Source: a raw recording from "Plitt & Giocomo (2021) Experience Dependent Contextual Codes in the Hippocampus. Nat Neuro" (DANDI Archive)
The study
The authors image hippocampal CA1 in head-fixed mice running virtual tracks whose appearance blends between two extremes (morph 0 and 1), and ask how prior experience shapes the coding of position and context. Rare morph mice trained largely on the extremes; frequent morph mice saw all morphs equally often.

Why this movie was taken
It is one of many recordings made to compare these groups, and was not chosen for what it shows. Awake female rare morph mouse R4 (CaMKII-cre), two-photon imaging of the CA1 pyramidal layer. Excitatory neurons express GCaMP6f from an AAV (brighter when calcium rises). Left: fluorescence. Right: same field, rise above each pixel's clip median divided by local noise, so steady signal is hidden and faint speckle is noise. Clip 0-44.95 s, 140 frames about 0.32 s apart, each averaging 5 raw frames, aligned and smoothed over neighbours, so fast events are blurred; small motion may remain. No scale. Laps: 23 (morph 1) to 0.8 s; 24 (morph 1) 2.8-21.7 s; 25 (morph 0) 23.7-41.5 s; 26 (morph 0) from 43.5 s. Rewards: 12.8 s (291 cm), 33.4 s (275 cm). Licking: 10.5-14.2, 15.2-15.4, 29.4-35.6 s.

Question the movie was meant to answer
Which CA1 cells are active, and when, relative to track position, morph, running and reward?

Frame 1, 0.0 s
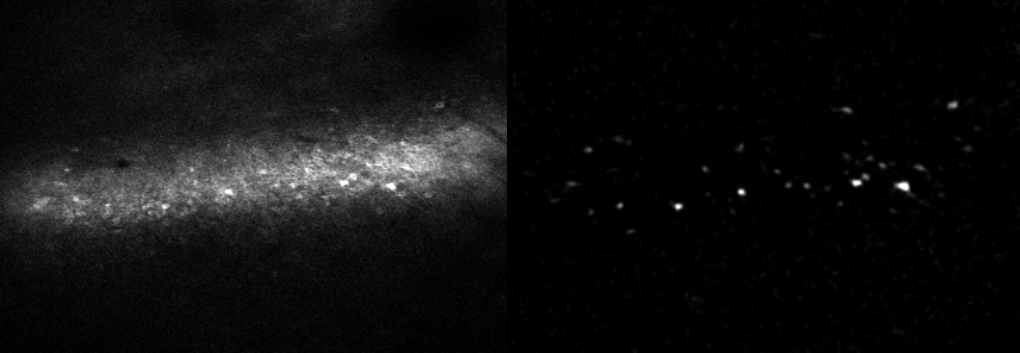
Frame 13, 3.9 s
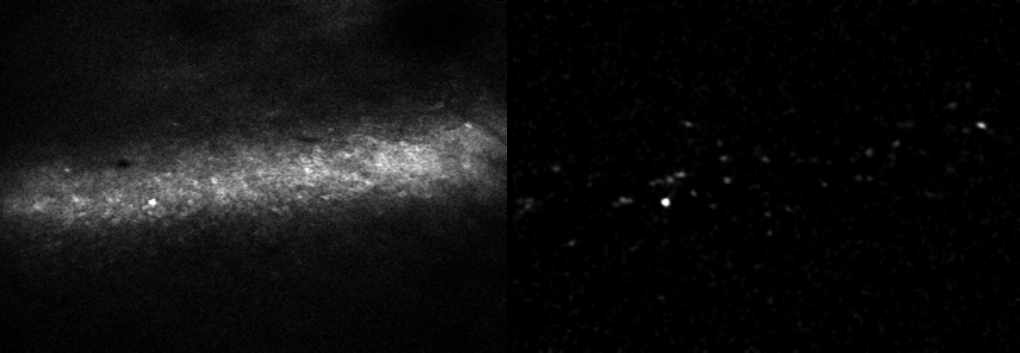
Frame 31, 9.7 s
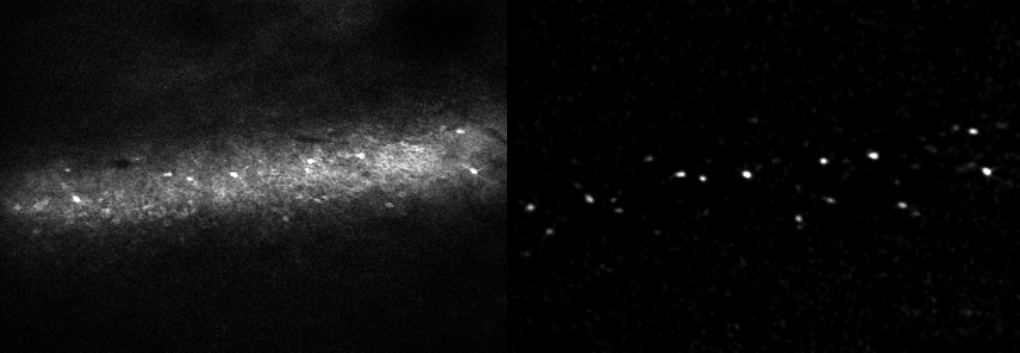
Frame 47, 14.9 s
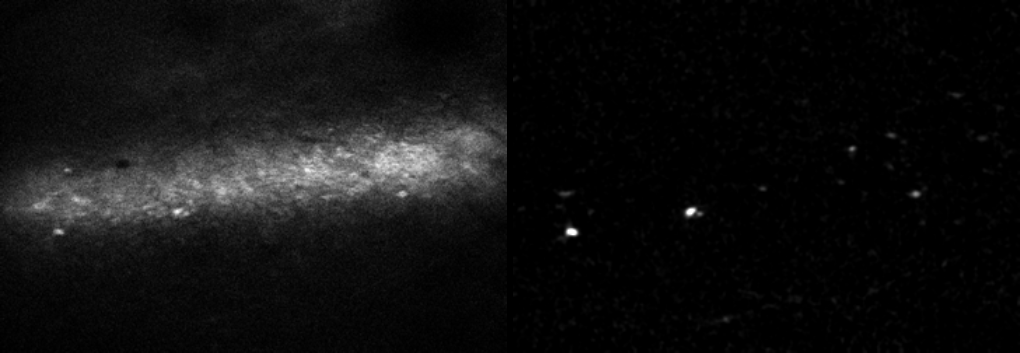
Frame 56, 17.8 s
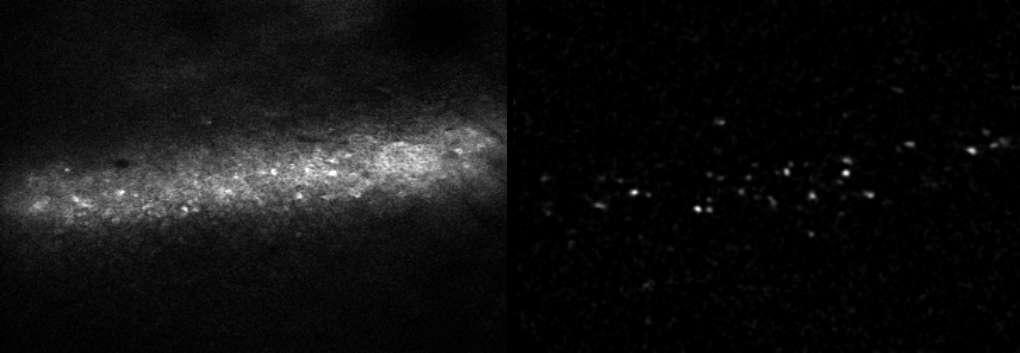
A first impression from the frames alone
A many-cell sequence repeats from lap end through the gap after both morph 1 laps, and only partly after morph 0. Matching sites by eye, about eight at 1.0 s reappear in the same places at 21.7 s, just around lap end: a close mid-layer pair, cells above it, a lower-edge cell and others. About five at 2.3 s, plus the spot outside the band, reappear at 22.3-23.0 s. My notes named only three repeaters, and my summary said late lap 23 did not match late lap 24. When aligned to lap end rather than to the broader late lap, they match in membership, though the leaders differ. The gap after lap 25 (morph 0, 42.4 s) shares only a few sites. Gaps 1 and 2 follow the same morph but precede different ones, so this part of the gap population may carry the context just left (a retrospective code) rather than the one coming. That last step is inference from three gaps.

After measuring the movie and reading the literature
Gap activity follows the finished track, but briefly
Around the end of a virtual lap, mouse hippocampal cells fire in a sequence specific to the track just left, but within about a second much of the gap activity is shared between tracks, and a memory outlasting the lap is not established.

The test most needed for a memory of the previous track, activity that begins in the gap and not at lap end, came out mostly negative, so the claim is narrowed.

What is seen is solid. Cells active around the end of lap 23 and in the following gap are active again after lap 24. Over the gaps the populations correlate at 0.54, against 0.09 and 0.31 for pairs with the third gap, and a shuffle never passed 0.25. Thirty-two cells are shared where nine are expected, and peaks inside the gap keep their order (rho 0.90). The displaced site joins the first two gaps and not the third.

Over the first 1.7 s, gaps following the same morph are the most alike in 4 of 4 movies that allow the comparison, from two rare morph mice. In three of these the matching gaps precede different morphs, so the track just left, not the one coming, sets this early similarity. The two remaining movies lack a suitable pair.

It fades fast. Over all four movies, cells with onsets just before lap end repeat in 120 of 238 same-previous comparisons and 101 of 488 others. For onsets one to two seconds after lap end the counts are 75 of 151 and 139 of 283, no difference. In the main movie late cells follow the coming morph at least as well: 23 of 32 for same next, 17 of 34 for same previous, 12 of 32 for neither.

Frame averaging and slow calcium could carry lap-end place cells into the gap. With every cell active near any of the three lap ends removed, the same-previous excess at 0.7-2.0 s clears zero in 1 of 4 movies, the main one, and only just (0.02 to 0.47). It is absent in 15970527 and reversed, not significantly, in 15970468. Blur is therefore the leading account of the previous-track effect, with the screen view, pauses and real memory left open. In 15970462 and 15970468 a 10.7 s pause is mixed with the comparison.

Gap length fits about 1.1 s plus 42 cm of running (14 gaps, coarse speeds), like the grey pause and tunnel in a later paper of this lab; that layout is inferred here. The source Methods could not be read.

Sequences reaching into the teleport, shared inter-trial states and delay sequences carrying an earlier cue are known. What would be new, an idle trace of the finished track that starts after it ends, needs full sessions with many gaps sorted by previous and next morph and equal pause length.

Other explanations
1. Calcium decay and averaging blur of lap-end place cells (5 raw frames per frame, 1-2-1 smoothing; roughly 0.5 s). For: the excess is greatest at lap end, gone by 1-2 s in the pooled counts, and mostly not significant after the common mask. Against: main still clears zero narrowly; rise-only correlation at 0.8-1.5 s is 0.57 v 0.23, 0.31 in main. About 45% as the main cause of the previous-track effect.
2. Track-specific view still on screen just after lap end. Later task shows grey; here unchecked. About 20%.
3. Internally held trace of the previous context: the novel reading. About 20%.
4. Behaviour, reward or pause length. In 15970462 the odd gap is a 10.7 s pause after an unrewarded lap, and in 15970468 one member of the same-previous pair is also a long pause, so morph and pause are confounded there. About 10%.
5. Pure shared gap sequence: real as a component (15970462 different-previous gaps keep order, rho 0.82 and 0.69) but cannot explain lap-end specificity. Prospective code: cannot explain 15970527, where the matching gaps precede morphs 0 and 0.5. Time proximity: rejected there, the matching gaps being 36 s apart. Together about 5%.

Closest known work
Nearest: PMC12229899 (Sosa, Plitt & Giocomo 2025; passages opened). Same lab; grey pause plus 50 cm grey tunnel, with CA1 sequences extending into the teleport period. Left as new: comparing gaps by the track just left, which the passages read do not do.
PMC11964937 (Sun et al. 2025; passages opened): 2 s dark teleport closes the state ring; track start and end stay correlated across trial types. Same: shared inter-trial state. Differs: here lap end is track specific; its two tracks shared most cues.
PMC12588557 (passages opened): CA1 delay sequences encode the preceding odour and time. Same idea, different task, cue needed for the task.
PMC12617488 (passages opened): contexts with grey timeout zones; nothing on previous context in the passages read.
PMC5575492 (abstract only): model of flickering between maps after a switch; theta scale.

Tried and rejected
Repeated frames, saturation, neighbouring-site halo and chance overlap do not explain the repeat. My own earlier claim that removing lap-end cells leaves the effect intact in three movies is withdrawn: a mask common to all three gaps removes it in 15970527 and weakens it in 15970462. My pooling of three movies had left out 15970468; adding it removes the late difference (75/151 v 139/283).
Measurements against the reading: 15970468 rise-only correlation for the same-previous pair is 0.09 at 0.3-1.0 s and -0.04 at 0.3-2.0 s, below the same-next pair at 0.25; main late rise-only, 1.2-2.0 s, is 0.17 for same previous and 0.24 for same next; 15970462 rise-only at 0.8-1.5 s barely separates, 0.50 v 0.46; 15970527 ties at 1.2-2.0 s, 0.19 v 0.19. 15970235 shows no cross-gap match and 15970498 only a different-previous, same-next match (0.40 at 0.8-1.6 s).
Not run: neuropil-corrected cell extraction on raw frames, whole-session decoding, screen content check; the clips and Methods available do not allow them.

